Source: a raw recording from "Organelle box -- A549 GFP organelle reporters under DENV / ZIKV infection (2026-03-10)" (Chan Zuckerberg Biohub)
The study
Live A549 human lung adenocarcinoma cells, each well carrying one GFP-tagged organelle marker, were imaged in 3D on a spinning-disk confocal in two uninfected wells, one Dengue virus well and one Zika virus well. The collection allows organelles to be compared with and without infection.

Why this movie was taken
It is one of 32 uninfected control fields for this marker (wells A1 and B1; this one is B1), beside 8 Dengue and 16 Zika fields. It was not chosen for what it shows and may be uneventful. Left panel: GFP-tagged NPM1, a nucleolus marker, in grey. Right panel: label-free phase of the same field, one plane, reconstructed from brightfield. Scale 0.353 µm per pixel. There are only 4 frames, at 0, 6, 12 and 18 h after the first frame, so cells can move, divide or detach unseen between frames. No virus was added to this well. GFP is a maximum projection that may not span the cells' whole depth; it is reduced in size and shown with gamma 0.7 and fixed contrast, and the brightest parts can saturate. No correction for bleaching, drift or focus was added. Fields of one well may overlap and are not independent replicates.

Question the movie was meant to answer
In uninfected cells, what do the NPM1 signal, the nuclei and the cells look like, and does anything change over 18 h?

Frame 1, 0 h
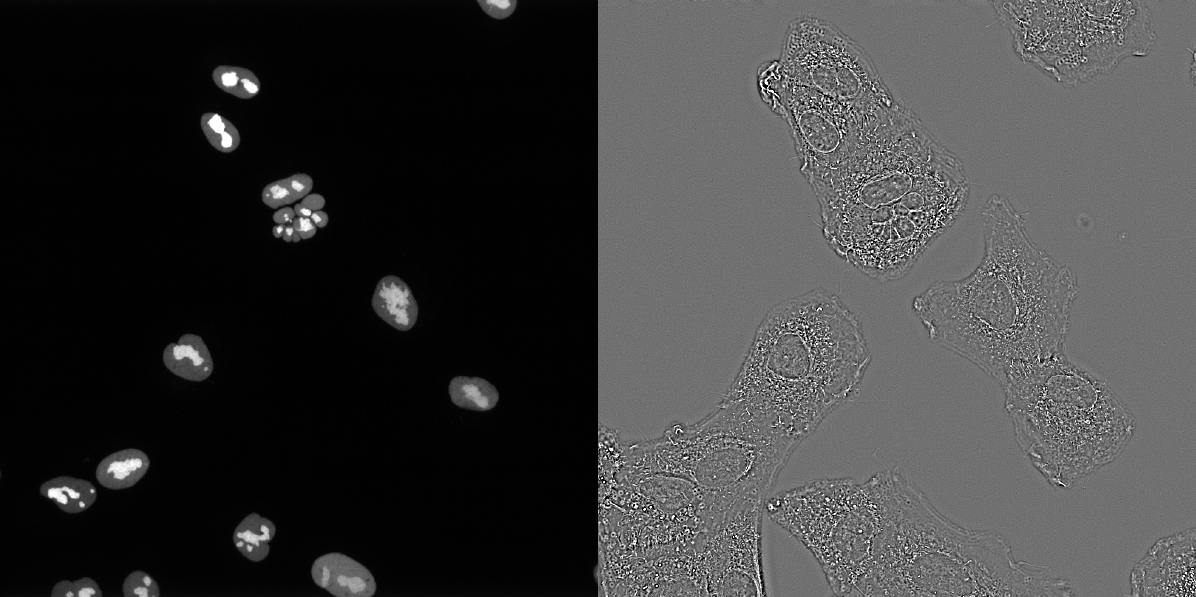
These A549 lung carcinoma cells are making ribosomes in their nucleoli, and GFP-NPM1 marks where. From other work, nucleoli assemble around ribosomal DNA transcribed by RNA polymerase I. NPM1 helps form their outer, liquid-like granular component, where ribosomal subunits mature, and exchanges with a dilute nucleoplasmic pool. Nucleolar stress or mitosis can release it. This virus-free well shows how much nucleoli and nuclei vary without infection, the baseline for the Dengue and Zika wells.

All the nuclei in view look interphase: NPM1 is concentrated in nucleoli over a dimmer nucleoplasm, with none spread through a rounded mitotic cell. Nucleoli range from one large, ragged-edged mass to a main body with two or more smaller satellites, probably reflecting fusion and differing ribosomal activity. Some nuclei are deeply notched rather than oval. Brightness also differs between cells, perhaps through unequal tagged-protein levels. The cells are flat and spread, in small groups with open space around them.

One nucleus is split into a cluster of unequal lobes or micronuclei beside an intact oval nucleus. Most pieces hold NPM1 foci, but one larger piece has none evident, perhaps because it lacks active ribosomal DNA. An earlier faulty mitosis is the likely cause. Apoptosis fits less well, since the surrounding cytoplasm remains spread and the nucleoli persist, though one frame cannot exclude it.

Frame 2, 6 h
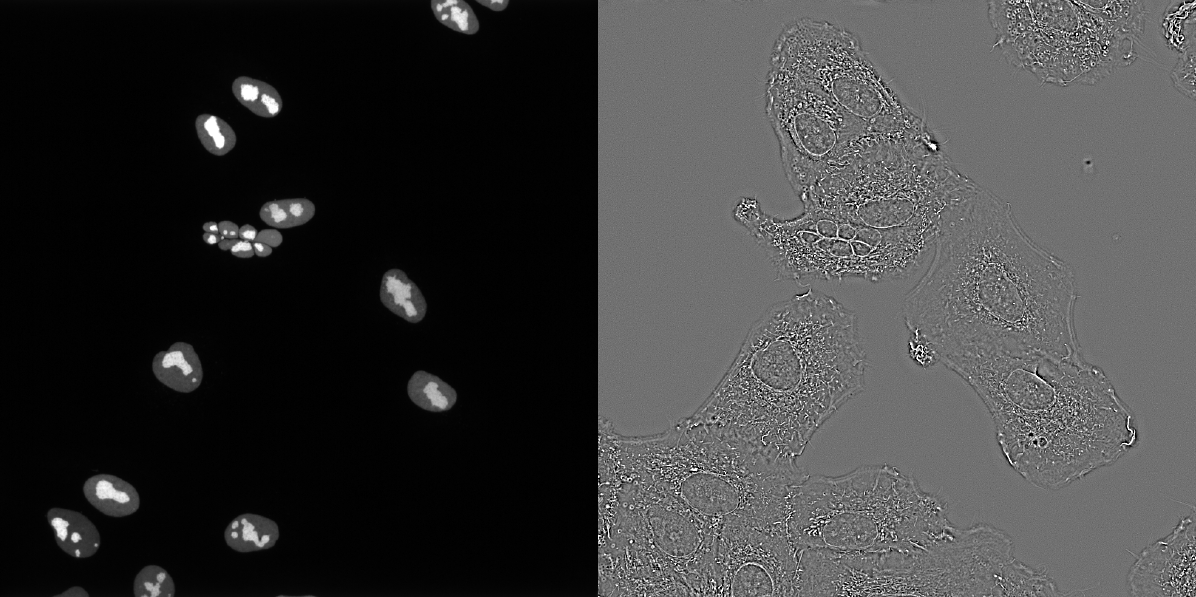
The fragmented nucleus belongs to a cell that is still alive and remodelling, which weakens apoptosis further. Its lobes have rearranged from a compact cluster into an elongated double row as the cytoplasm around them extended a blunt protrusion away from the neighbouring intact nucleus. Cytoskeletal forces probably repositioned the lobes during this shape change. Most pieces keep NPM1 foci, while the larger piece shows at most one tiny, faint focus, consistent with little or no active ribosomal DNA. Whether the intact nucleus shares this cytoplasm remains unclear.

Elsewhere, nucleoli largely keep their individual layouts: the indented nucleus retains its curved mass and small satellite, and NPM1 remains concentrated in nucleoli rather than released, giving no sign of nucleolar stress. One ragged nucleolus has become smoother and more compact, perhaps through coalescence or altered ribosomal activity, though nuclear rotation could contribute.

The cells remain motile: one on the right has spread to meet the upper group, and the two lower groups have closed the cleft that separated them. No mitosis is visible at this time point.

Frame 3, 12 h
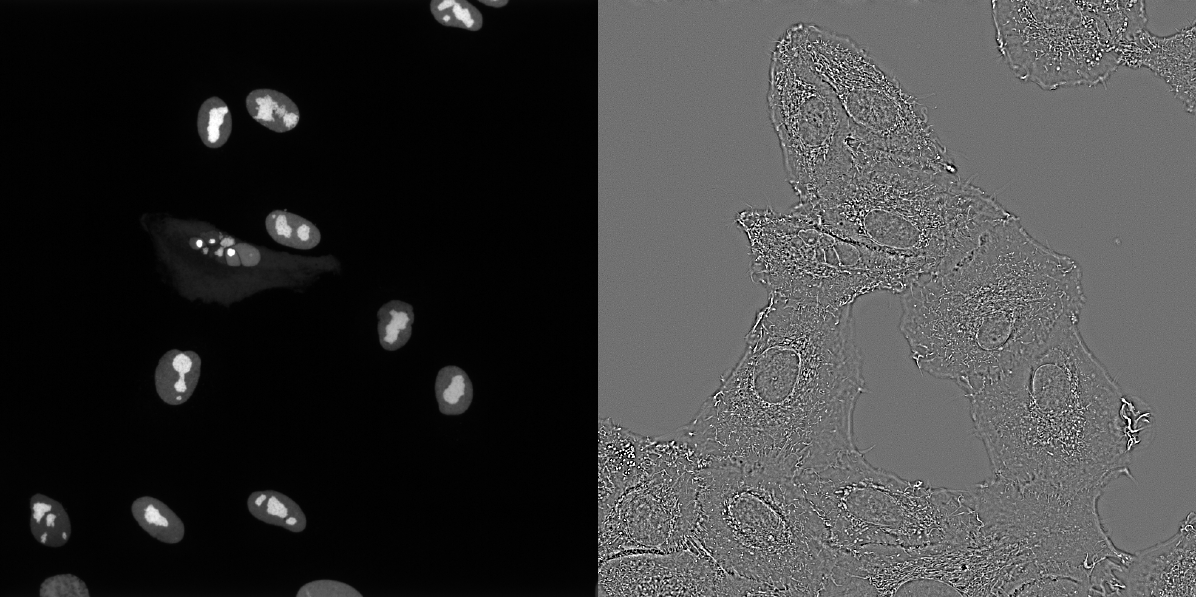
The cell with the fragmented nucleus has lost nuclear compartmentalisation: NPM1 now fills its cytoplasm out to the cell's tips, and several lobes have lost more than half of their nucleoplasmic signal. Envelope rupture is the likely cause; in other cells, micronuclei often rupture where the lamina has gaps, and the trigger is mostly unknown, though actomyosin compression may add to it in large ones [PMC8605325]. The large nucleolus-poor lobe and at least one neighbour still hold NPM1, so the lobes failed unequally. Several nucleoli have dimmed or shrunk, the largest at 6 h probably to a quarter of its area or less, as if they too released NPM1, while a few compact foci stay very bright and about the same size. The cell remains spread, and its cytoplasm and lobes together hold about as much NPM1 as the lobes did before, arguing against mitotic rounding or gross plasma-membrane rupture, though early death is possible.

The leak also settles an earlier doubt: the adjacent oval nucleus lies outside the NPM1-filled cytoplasm, so it almost certainly belongs to another cell.

At the lower edge, one partly visible nucleus has no nucleolus in view. Its NPM1 is mottled through the nucleoplasm while its cytoplasm stays dark, as expected of a cell entering mitosis, when nucleoli disassemble before the envelope opens. Prophase is therefore likely, although nucleoli could lie beyond the edge.

Elsewhere, NPM1 stays nucleolar. The indented nucleus's curved nucleolus has become a dumbbell, perhaps by liquid-like remodelling or nuclear rotation. Spreading cells now join the upper and lower groups around a gap.

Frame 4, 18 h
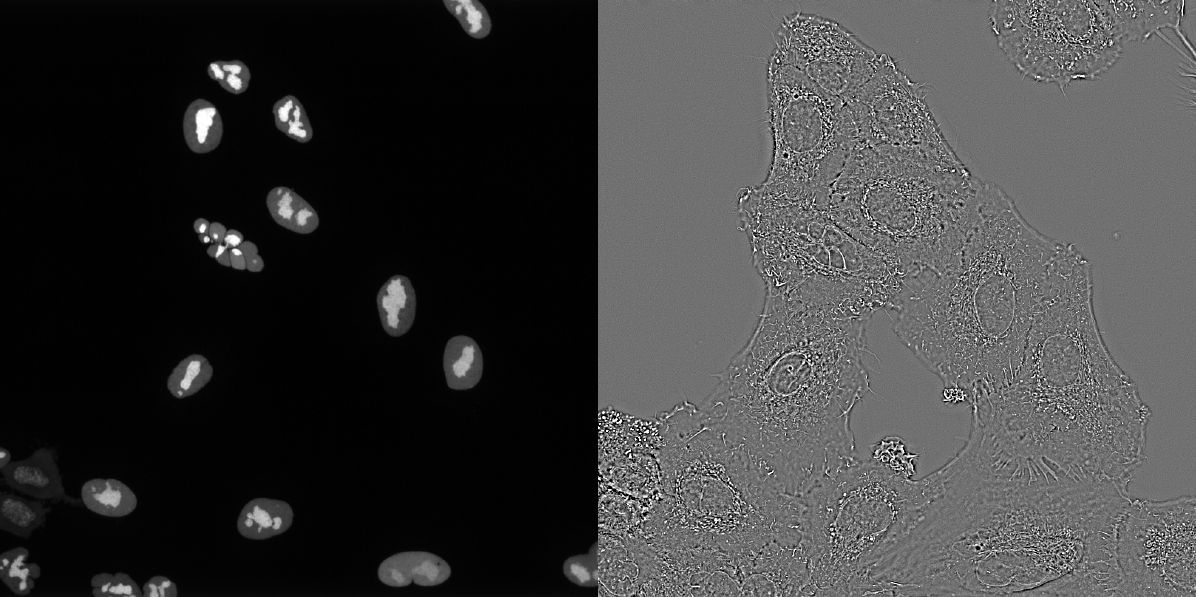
The cell with the fragmented nucleus has survived and recompartmentalised its NPM1: the cytoplasm is as dark as before the leak, and most lobes have refilled with nucleoplasmic signal. The nucleoli that had shrunk or dimmed are large and bright again, while the foci that stayed bright have hardly changed. This corrects my suggestion of early death and makes the nucleolar loss look reversible. Envelope resealing followed by nuclear import is the likely route; in other cells, BAF and ESCRT-III help repair ruptures [PMC8909658, PMC6465242], although micronuclei often stay ruptured through interphase [PMC8605325]. The nucleolus-poor lobe persists with only a small focus, arguing against division of this nucleus.

The upper group now has three cells instead of two. Two smaller nuclei with bright, branched nucleoli are probably daughters of the cell with the ragged nucleolus, which divided unseen.

At the lower left edge, two adjacent cells hold NPM1 in cytoplasm around dim, mottled nuclei. They are probably just completing mitosis, reimporting NPM1 and rebuilding nucleoli; paired cells in another uninfected field look the same, though stress remains possible. Nearby, two touching nuclei at the bottom edge, at least one deeply lobed, already have well-formed nucleoli. They may be daughters of the cell that looked prophase at 12 h. Control cells can therefore show cytoplasmic NPM1 without virus.

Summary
Nucleoli are phase-separated ribosome factories, and NPM1 helps form their granular component while exchanging with the nucleoplasm. NPM1 can shuttle to the cytoplasm, but an intact envelope and import keep most of it nuclear. In most A549 cells here NPM1 stays nucleolar over a dimmer nucleoplasm, while the nucleoli change shape between frames, probably by coalescence, altered ribosomal activity or nuclear rotation.

At 0 h one nucleus is already split into lobes or micronuclei, probably after a faulty mitosis. By 6 h its lobes have spread into a double row as the cell extends. At 12 h NPM1 fills its cytoplasm, several lobes are depleted and some nucleoli have shrunk or dimmed, probably after envelope rupture; the cell as a whole keeps about the same amount of NPM1. By 18 h NPM1 is nuclear again and those nucleoli have regrown, so the cell recovered, presumably by resealing and import.

Cells spread and joined neighbours around a gap. At 12 h a nucleus at the lower edge looks prophase, with mottled NPM1 and no nucleolus in view. By 18 h the upper group has gained a nucleus, probably through an unseen division, and two lower-left cells show cytoplasmic NPM1.

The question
Partly answered. In this control field most nuclei are smooth ovals, some indented or lobed, with one to several compact, ragged or branched nucleoli whose brightness differs between cells (all frames). Cells are flat, motile and increasingly joined (6–18 h). Most keep nucleolar NPM1 throughout, with no field-wide release. The exceptions are the lobed nucleus, which leaks at 12 h and recovers by 18 h, the mottled nucleus at 12 h, and the lower-left pair at 18 h. Cytoplasmic NPM1 therefore does not by itself indicate infection. Six-hour gaps hide divisions and the timing of the leak, and one field cannot give frequencies. Small brightness trends are unreliable with uncorrected focus and bleaching.

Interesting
1. Reversible leakage from the lobed nucleus. Loss and regain of compartmentalisation is clear; rupture and repair are inferred, with moderate confidence. Image every few minutes with an NLS reporter, cGAS and BAF or CHMP4B, then deplete the repair factors.

2. Lobes differ within one cytoplasm. The large lobe, with at most a small focus, kept most of its nucleoplasmic NPM1 at 12 h while several others lost more than half. Lobes may differ in ribosomal DNA content and envelope strength; in other cells larger micronuclei carry more lamin B1, but this only partly predicts stability [PMC8605325]. The difference is clear, but the cause is speculative. Combine rDNA FISH, UBF, lamin B1 and nascent-RNA labelling, followed back to the live cell.

3. Paired cells with cytoplasmic NPM1 and dim, mottled nuclei at 18 h. They are probably daughters rebuilding nuclei and nucleoli after mitosis; similar pairs occur in another uninfected field. Their parent cannot be assigned: the nearby cell with several nucleoli at 12 h or a cell beyond the edge are both possible. Moderate confidence, since no division was seen and stress could look similar. Faster imaging with a histone marker, plus stress and death markers, would separate these.

